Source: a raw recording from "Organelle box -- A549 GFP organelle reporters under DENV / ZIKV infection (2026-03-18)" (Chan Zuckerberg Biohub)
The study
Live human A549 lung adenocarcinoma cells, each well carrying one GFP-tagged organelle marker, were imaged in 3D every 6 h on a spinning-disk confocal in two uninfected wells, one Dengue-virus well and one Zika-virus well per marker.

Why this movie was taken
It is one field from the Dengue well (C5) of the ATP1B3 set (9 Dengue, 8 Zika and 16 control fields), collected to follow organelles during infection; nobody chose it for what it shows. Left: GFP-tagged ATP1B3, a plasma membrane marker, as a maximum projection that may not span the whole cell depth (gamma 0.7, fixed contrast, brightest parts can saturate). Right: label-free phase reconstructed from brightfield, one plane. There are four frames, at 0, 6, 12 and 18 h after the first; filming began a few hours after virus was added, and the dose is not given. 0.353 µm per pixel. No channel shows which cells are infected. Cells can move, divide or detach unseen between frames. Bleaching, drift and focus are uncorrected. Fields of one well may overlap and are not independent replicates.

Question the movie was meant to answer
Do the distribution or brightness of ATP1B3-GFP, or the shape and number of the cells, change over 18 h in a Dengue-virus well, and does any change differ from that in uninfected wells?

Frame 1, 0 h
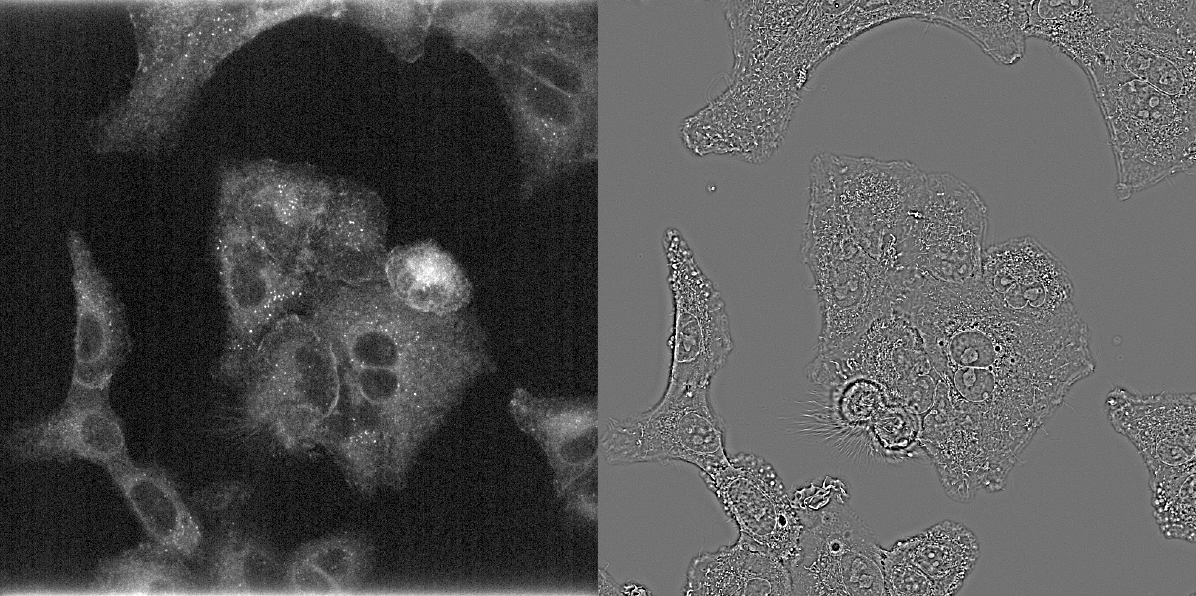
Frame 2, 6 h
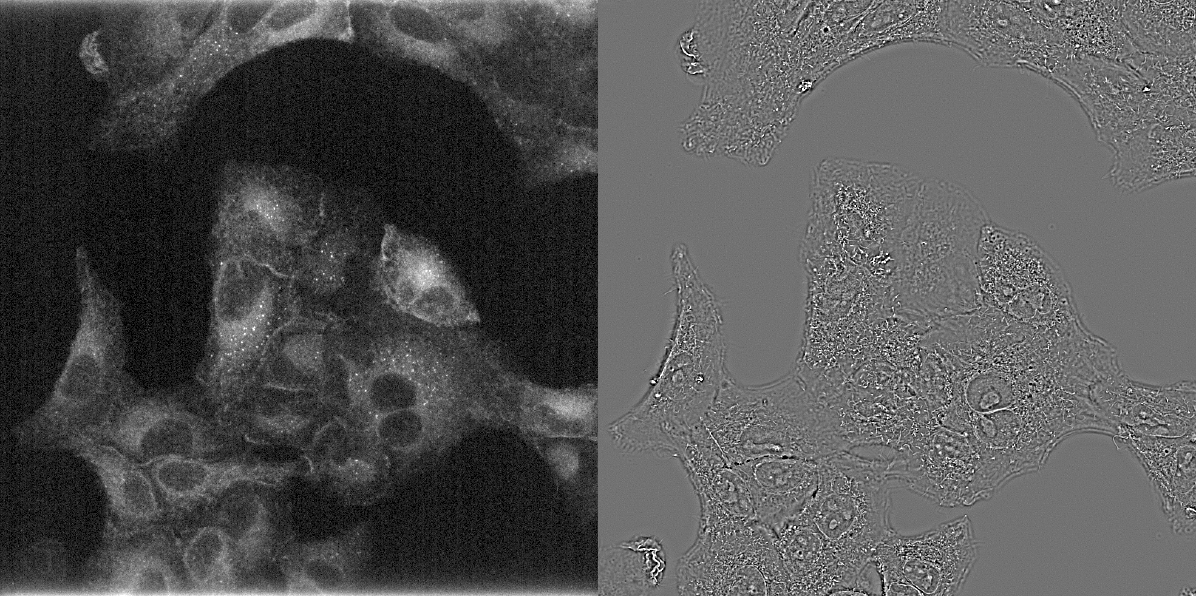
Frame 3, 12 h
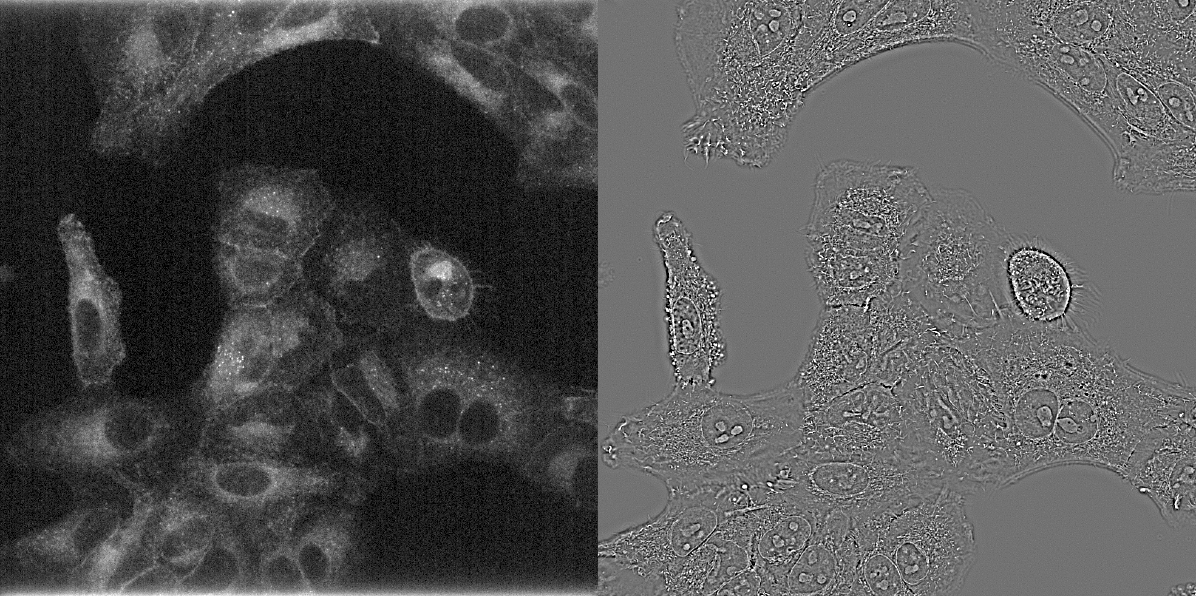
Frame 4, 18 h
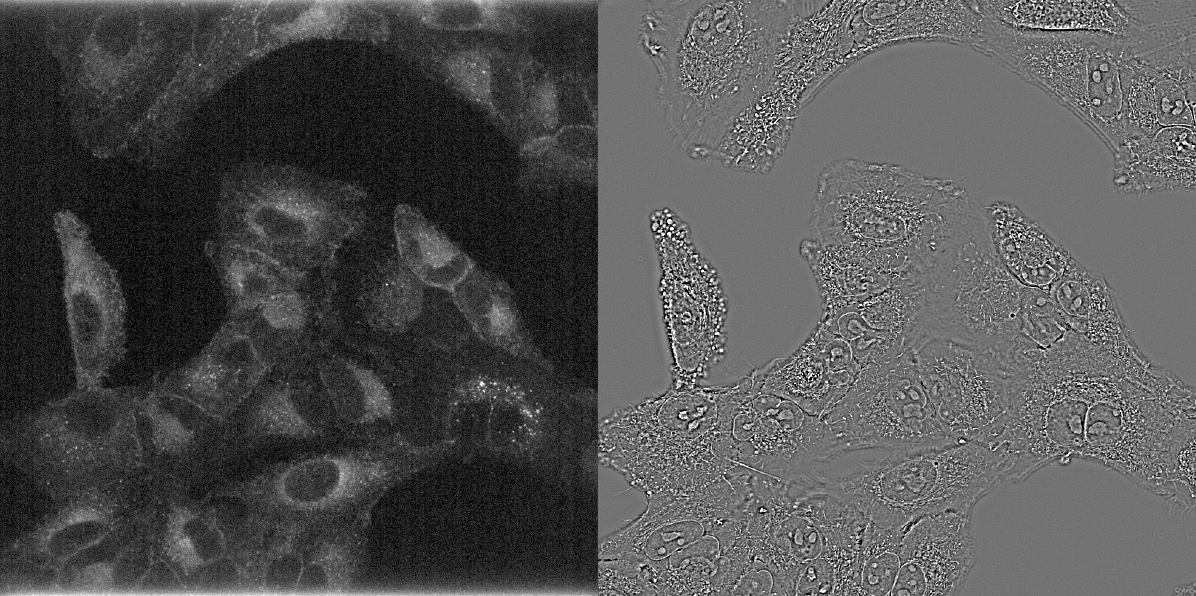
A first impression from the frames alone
ATP1B3 level falls in the Dengue well while cells spread, unlike in control wells. Frames: ATP1B3 dims across the sheet, most broadly between 12 and 18 h, without a shared blur or wide cell loss. The earlier notes measured about 71% of the starting level at 18 h, about 67% in two other fields of this well, and 94 to 109% in three control fields, where total signal rises with spreading. Thinning alone therefore fits poorly. Established knowledge: Dengue can repress host translation. Inference: pump synthesis no longer keeps pace with growth, or turnover is faster. A one-well illumination, culture or focus difference remains open.

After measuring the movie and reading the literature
Dengue-well cells lose a tagged sodium-pump subunit
In three fields of one dengue-virus well, the average glow of a tagged sodium-pump subunit per unit cell area fell by about 30% over 18 hours while two uninfected fields stayed level, in line with a published two-fold drop of this protein in dengue-infected cells of the same type.

ATP1B3 is the beta-3 subunit of the sodium-potassium pump. It is made in the ER and sent to the surface; the GFP-tagged form here shows an ER-like perinuclear pool and thin surface lines.

What cannot be tested comes first. No channel marks infection, all Dengue fields share one well, and neither full z-stacks nor other markers were available. Cause and mechanism are therefore inference.

The measured fall is real at the level of field averages. Mean signal per cell area reached 72%, 70% and 69% at 18 h in 3 of 3 Dengue fields, against 107% and 100% in two uninfected fields. Masks and background choices did not change this. Area grew in every field, at least as much in controls, but controls gained 40-54% in total signal while Dengue fields lost 5-12%. Thus much of the Dengue fall in the mean is arithmetically dilution, and what differs is that no signal is added. The one Zika field ended at 80% after rising to 125% at 6 h, perhaps partly focus. Against a clean separation, 15 of 28 control tiles also dimmed and the tile ranges overlap.

It is not true of all cells. Of four cells followed in the Dengue well, two dimmed and two held, one of these only to 12 h. The two that dimmed are both binucleate, so cell type may matter. They lost signal at every radius, to 36% and 47% within 60 pixels, so movement toward the nucleus does not explain them. A stable and a dimming cell in the same frames argue against lamp, bleaching or well-wide focus. Maximum projection reports the brightest plane, not the amount, so thinning or a shift out of depth could still contribute. Bright juxtanuclear domains, seen by eye at 12-18 h, resemble perinuclear ER compartments reported for Zika, but my field index for them was inconsistent.

The best explanation is infection-driven loss of the subunit, about 60% likely. Repressed host translation, reported for Dengue in Huh7 and A549, is a sound candidate; degradation, trafficking or competition for ER insertion would look alike. A well difference remains open.

No paper comes with the record, yet the central result is in print: a proteome of Dengue-2-infected A549 cells lists ATP1B3 at 0.50 of mock at 28 h, in the nuclear extract. What remains new is a live time course and unequal loss in a handful of cells. That is useful agreement, but modest as a discovery.

Deciding tests: z-stack integrals in all 33 fields, viral antigen in the same cells, and the other GFP markers on the plate.

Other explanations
1. Thinning by spreading (about 10% as sole cause). For: DENV area grows 27-33% while total falls only 5-12%, so within DENV fields most of the fall in the mean equals dilution. Against: control area grows as much or more without a falling mean. What differs is failure to add signal.
2. Lamp, bleaching or well-wide focus (about 8%). Against: in the same frames one cell holds and one falls to 36%. Open: Zika phase texture rises 24 to 40, so its 6 h peak and later fall may include focus.
3. Redistribution or thickness change out of the projected depth (sole cause about 10%, contributor about 25%). For: compact juxtanuclear bright domains and dark periphery seen by eye, not counted, in DENV and Zika fields at 12-18 h. Against: both dimmed cells lose signal at all radii, perinuclear included; my blob index rose in the main field but was non-monotonic in DENV_0 and DENV_8 and flat in Zika. The z-stack is needed.
4. Culture or well difference unrelated to virus (about 12%). One DENV and one Zika well cannot exclude it.
5. Loss of bright cells or outgrowth of dim ones: a contributor at most. Two persistent cells dim in place and no wide detachment is seen; the DENV_0 and spindle cells do not speak for a uniform loss.

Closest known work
Nearest: PMC3966871 (opened): SILAC proteome of DENV-2-infected A549, MOI 5, 28 h. Same: virus, cell line, protein, direction; ATP1B3 DV2/mock 0.50 in Table 2. Differs: bulk endogenous protein in the nuclear extract, one time, no imaging. Left as new: a live time course of a tagged form and unequal loss between a few cells.
PMC5225315 (opened): DENV, ZIKV and WNV repress host translation in Huh7, DENV also in A549. Same: candidate cause and viruses. Differs: ATP1B3 not in the passages read.
PMC10754076 (opened): ZIKV concentrates ER in perinuclear compartments. Same: look of the juxtanuclear domains. Differs: ER marker, no ATP1B3 level.
PMC7363852 (opened by keyword): pump inhibitors block ZIKV; passages found give no ATP1B3 level.
PMC13705241 (opened by keyword): WNV lowers many host proteins in Huh7 (abstract); no ATP1B or ATP1A1 match.
PMC6521869 (opened by keyword): DENV/ZIKV NS4A and NS4B use the EMC (abstract); no ATP1B3 match.
PMC9456234 (abstract only): ATP1B3 nearly absent in mouse lacking EMC10.
PMC9640912 (abstract only): live ER reporter in DENV infection.

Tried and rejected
Field-wide blob index for juxtanuclear gathering: inconsistent, not relied on. Signal per nucleus: edge cells made the counts unreliable, so none are reported. Gathering of signal at the nucleus as the reason the two cells dim: not supported in the projection. Mask or background choice as cause: rejected. Lamp or bleaching alone: rejected for the main field. DENV_0 large cell not followed to 18 h, as it appears to have divided. A further literature search was refused.

